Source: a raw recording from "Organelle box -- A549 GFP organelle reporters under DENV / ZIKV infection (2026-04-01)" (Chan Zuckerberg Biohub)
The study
Live A549 human lung adenocarcinoma cells, each well carrying one GFP-tagged organelle marker (SEC61B, TOMM20, EEA1 or CLTA), were imaged in 3D on a spinning-disk confocal. Wells were uninfected or had received Dengue or Zika virus. With the EEA1 marker, each of these three conditions was filmed in two wells, 16 or 17 fields per condition.

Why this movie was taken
It is one field of that collection, from Zika well C6, not chosen for what it shows, so it may be uneventful. Left panel: GFP-tagged EEA1, a marker for early endosomes, as a maximum projection that may not span the cells' whole depth. Right panel: label-free phase of the same field, one plane. Both are grey; 0.352 µm per pixel. There are only 4 frames, at 0, 6, 12 and 18 h after the first. Filming began a few hours after virus was added; the exact delay and the dose are not given. No channel reports which cells are infected. Cells can move, divide or detach unseen between frames. Fluorescence is reduced in size and shown with gamma 0.7 and fixed contrast; the brightest parts can saturate. Bleaching, drift and focus are not corrected.

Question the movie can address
Over 18 h in a Zika-exposed well, do the EEA1 signal, its distribution, or the cells' number and shape change, and if so how?

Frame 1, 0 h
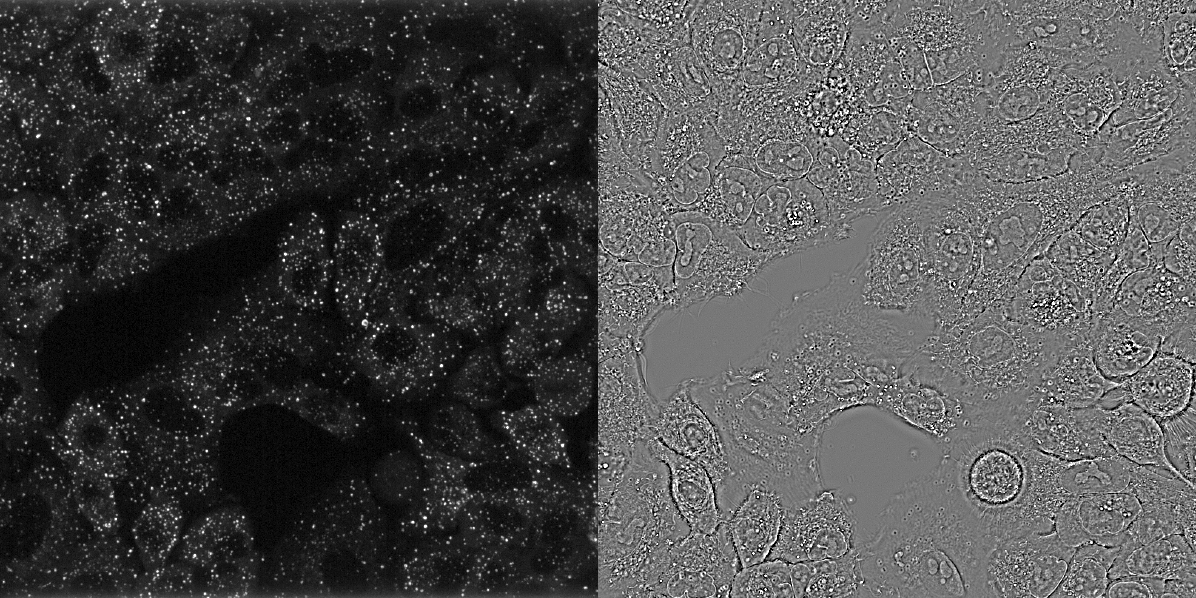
These A549 cells, an epithelial line from a lung adenocarcinoma, are sorting internalized cargo through many separate early endosomes. EEA1 marks that compartment: from other work, it is recruited from the cytosol by Rab5-GTP and the lipid PI3P, and it tethers incoming vesicles so they can fuse before cargo is recycled or sent toward lysosomes. Here EEA1 forms nearly three thousand detectable puncta across the field, scattered through the cytoplasm over a faint diffuse pool, probably unbound protein, while interphase nuclei stay dark. Most puncta are too small to resolve, but one beside the nucleus of a well-spread cell looks ring-shaped, as expected if EEA1 coats the membrane of an enlarged endosome.

In other cells, Zika enters by clathrin-mediated endocytosis, passes EEA1 endosomes within minutes and fuses from acidified late endosomes (PMC6500006), then replicates on ER membranes. Since virus was added hours ago, the movie probably tests later effects on endosomes and cell survival more than first entry.

The layer is nearly confluent and mostly well spread, with intact nuclei and nucleoli, and flat cells border two cell-free gaps. One cell has fully rounded, with fine retraction fibres around it, and holds mostly diffuse EEA1 with few bright puncta and no dark nucleus; mitosis fits best, though detachment is possible and its endosomes may lie outside the projected depth. Another, less completely rounded cell keeps many EEA1 puncta. A coarsely granular cell in the upper layer may be stressed. None of these identifies infection, so this is a baseline only within this well.

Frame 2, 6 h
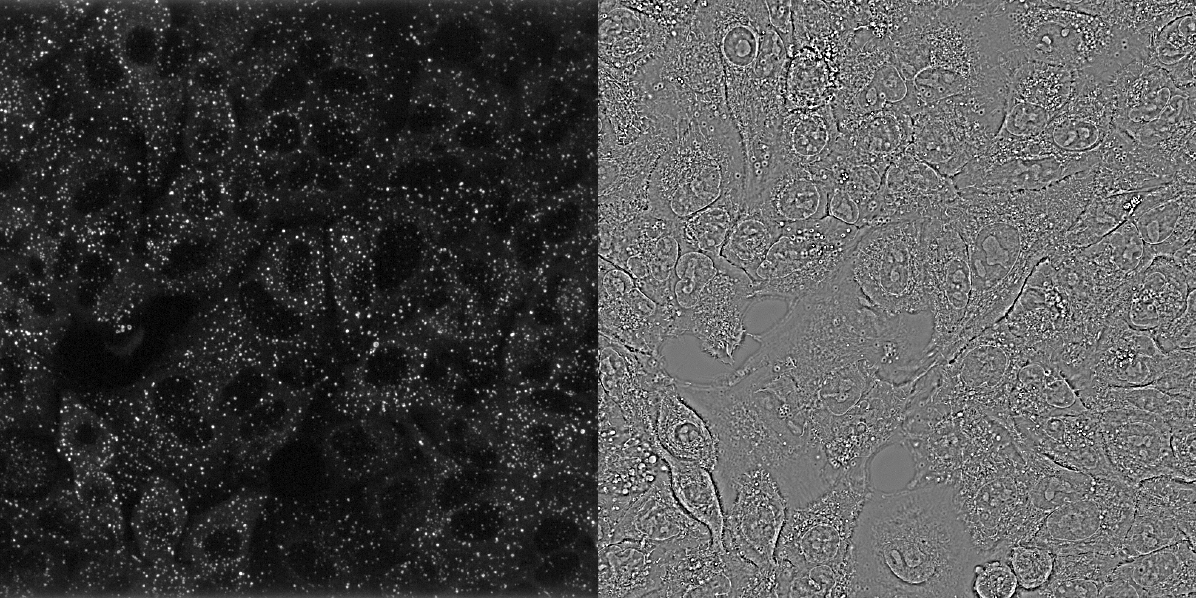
The cells are moving and spreading into open space: about four-fifths of the bare area has been covered, leaving small remnants of both gaps, and cytoplasm with EEA1 puncta now occupies much of the former larger gap, still at about half the density elsewhere. This probably reflects actin-driven protrusion, though division may contribute. Such activity argues against widespread loss of adhesion so far, but does not show whether these cells are infected.

EEA1 remains on many dispersed puncta without obvious field-wide clustering or loss, so early endosome identity appears maintained. The enlarged endosome, or a similar successor, still lies beside what is probably the same nucleus. Several new EEA1 rings have appeared in a cell entering the remaining larger gap, just behind its rough, folded leading edge, where a faint crescent of EEA1 signal lies. They may be newly formed macropinosomes, which in other cells recruit EEA1 through PI3P (PMC4179697).

The isolated round cell is no longer at its earlier position. Two smaller round cells in contact lie about 35 µm away and could be its daughters; they carry EEA1 puncta, as cells re-entering interphase would, but six hours without images leaves detachment or flattening possible. The granular cell persists, consistent with local stress. Another cell at the edge of the field is packed with large vesicles in phase, yet its EEA1 shows only fine puncta and no rings, so these are probably later compartments, vacuoles or lipid droplets rather than swollen early endosomes.

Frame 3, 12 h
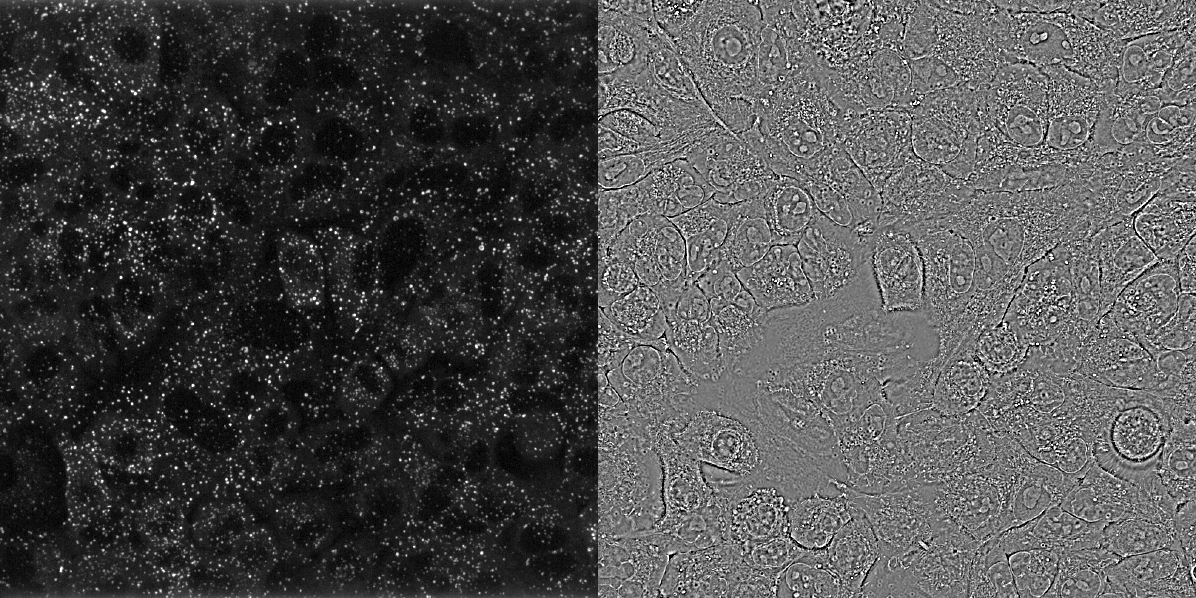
The cells have closed the layer: no bare area of any size remains, and both former gaps now hold granular, nucleated cells rather than thin edges alone. EEA1 puncta there have risen to nearly the density of the surrounding layer, so the incoming cells brought or rebuilt their early endosomes. Only a narrow strip of the larger gap is still thin and poor in puncta. The smooth, organelle-poor area beside it belongs to very flat cells that were already there. The cluster of EEA1 rings at that gap's margin is gone, which fits short-lived macropinosomes that matured or shrank, though loss from the projection is possible.

Shape changes are local. A cell bordering the smooth area, probably one that was well spread at 6 h, has contracted into a compact, sharply outlined body. Its puncta are now packed together, so its brighter look need not mean more endosomes. Another cell has rounded, with mostly diffuse EEA1, some small puncta and no dark nucleus, closely resembling the round cell at 0 h; mitosis explains both best, though early detachment is not excluded. The two small round cells seen at 6 h are no longer evident, so they may have respread. A coarsely granular cell remains in the upper layer.

Puncta look denser in one patch of the upper layer, which already stood out at 0 h, but elsewhere remain dispersed. There is no field-wide endosomal collapse or cell loss, and any Zika effect remains unidentified.

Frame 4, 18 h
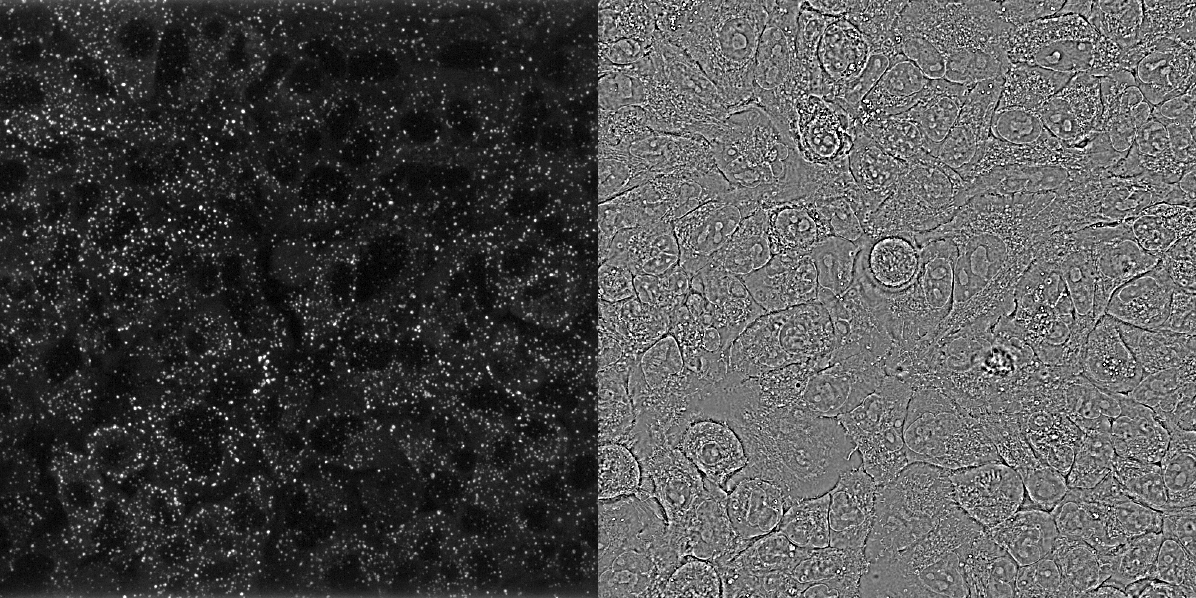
The cells have kept spreading and have become more crowded, while staying a complete, adherent layer. About 90 nuclei or rounded cells can be counted by eye, against nearly 70 at 0 h, more than the closed gaps alone would hold at the old density, so division probably contributed, along with cells moving in. Granular cytoplasm with EEA1 puncta now fills much of the thin area left at 12 h, though smooth, organelle-poor patches persist lower down.

Early endosomes remain numerous and dispersed. The main local change in EEA1 is a new group of large, bright structures, at least one ring-like, in thin cytoplasm between the two closed gaps. Fused endosomes or macropinosomes could explain them; a viral cause cannot be assigned.

Where the contracted cell stood, a smooth round cell now shows diffuse EEA1, few bright puncta and no dark nucleus, like the round cells before it. It may be the same cell, and the missing nuclear exclusion favours mitosis with nuclear envelope breakdown. The round cell at 12 h is gone, having respread or detached. Elsewhere, a small, dense granular body may be a dying cell, and a coarsely granular cell persists in the upper layer, perhaps the earlier one.

Over 18 h, this field shows neither widespread cell loss nor endosomal collapse. EEA1 signal over cell-covered area rose by about a tenth; two uninfected fields of the collection rose by about 7 and 17% while their gaps also shrank. That gives no sign of a Zika effect, but without infection status a subtle one cannot be excluded.

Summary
A549 cells sort internalized cargo through early endosomes, where, from other work, Rab5-GTP and PI3P recruit EEA1 to tether incoming vesicles. Throughout the movie, EEA1 marks roughly three thousand dispersed puncta over a faint cytosolic pool, excluded from interphase nuclei.

At 0 h the layer borders two cell-free gaps. By 6 h cells have covered about four-fifths of this space, and EEA1 rings sit just behind the folded edge of a cell entering the larger gap, possibly macropinosomes. By 12 h the gaps are closed by granular, nucleated cells whose puncta are nearly as dense as elsewhere, and those rings are gone. By 18 h the layer is more crowded, cytoplasm rich in puncta fills much of a flat area beside the former gap, and a new group of large EEA1 structures has appeared.

Individual cells round up at 0, 12 and 18 h with mostly diffuse EEA1 and no dark nucleus, probably in mitosis. A small, dense body at 18 h may be a dying cell. The layer remains adherent.

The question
The movie answers partly. EEA1 is not lost and does not collapse into clusters. Its total signal rises by nearly a fifth, partly because cells fill the gaps; over cell-covered area, signal and puncta density each rise by about a tenth. Two uninfected fields show similar or larger total rises and about 7 and 17% over cell-covered area, so this is no sign of a Zika effect. Local changes are the rings at 6 h and the large structures at 18 h; a dense patch in the upper layer is present at 0 h and stands out most at 12 h. Cells spread between 0 and 12 h, and a few contract or round. Their number rises, from nearly 70 to about 90 by an approximate count by eye, and nuclei pack closer together; division and entry into the field cannot be separated. Gaps also shrink in uninfected fields. The movie cannot attribute any change to Zika, because infected cells are unidentified and there is no pre-virus frame. An intact layer does not exclude infection: in other work, low-dose Zika left the confluency of normal A549 cells unchanged for six days (PMC7349056).

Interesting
1. EEA1 rings appear behind the leading edge of a cell closing a gap at 6 h and are absent at 12 h. They could be macropinosomes formed by ruffling; I am moderately unsure, since swollen endosomes would look similar. Minute-scale 3D imaging with fluid-phase dextran, with and without a macropinocytosis inhibitor, would test this.

2. Round cells at 0, 12 and 18 h all carry mostly diffuse EEA1 and lack a dark nucleus, which favours mitosis. EEA1 may partly leave endosomes, or the puncta may lie outside the projection. In mitotic U2OS cells EEA1 still overlaps with Rab5 on vesicles dispersed in the cytoplasm (PMC6163544), which argues against complete release. A DNA dye, full-depth stacks and a second endosomal marker would separate these.

3. One cell holds unusually large, bright EEA1 structures at 18 h. Endosome fusion, delayed maturation or macropinosomes could explain them, and a link to Zika is only a guess. Staining for viral E protein or dsRNA, alongside Rab5, Rab7 and a PI3P probe, and scoring such cells in infected and uninfected wells, would test it.

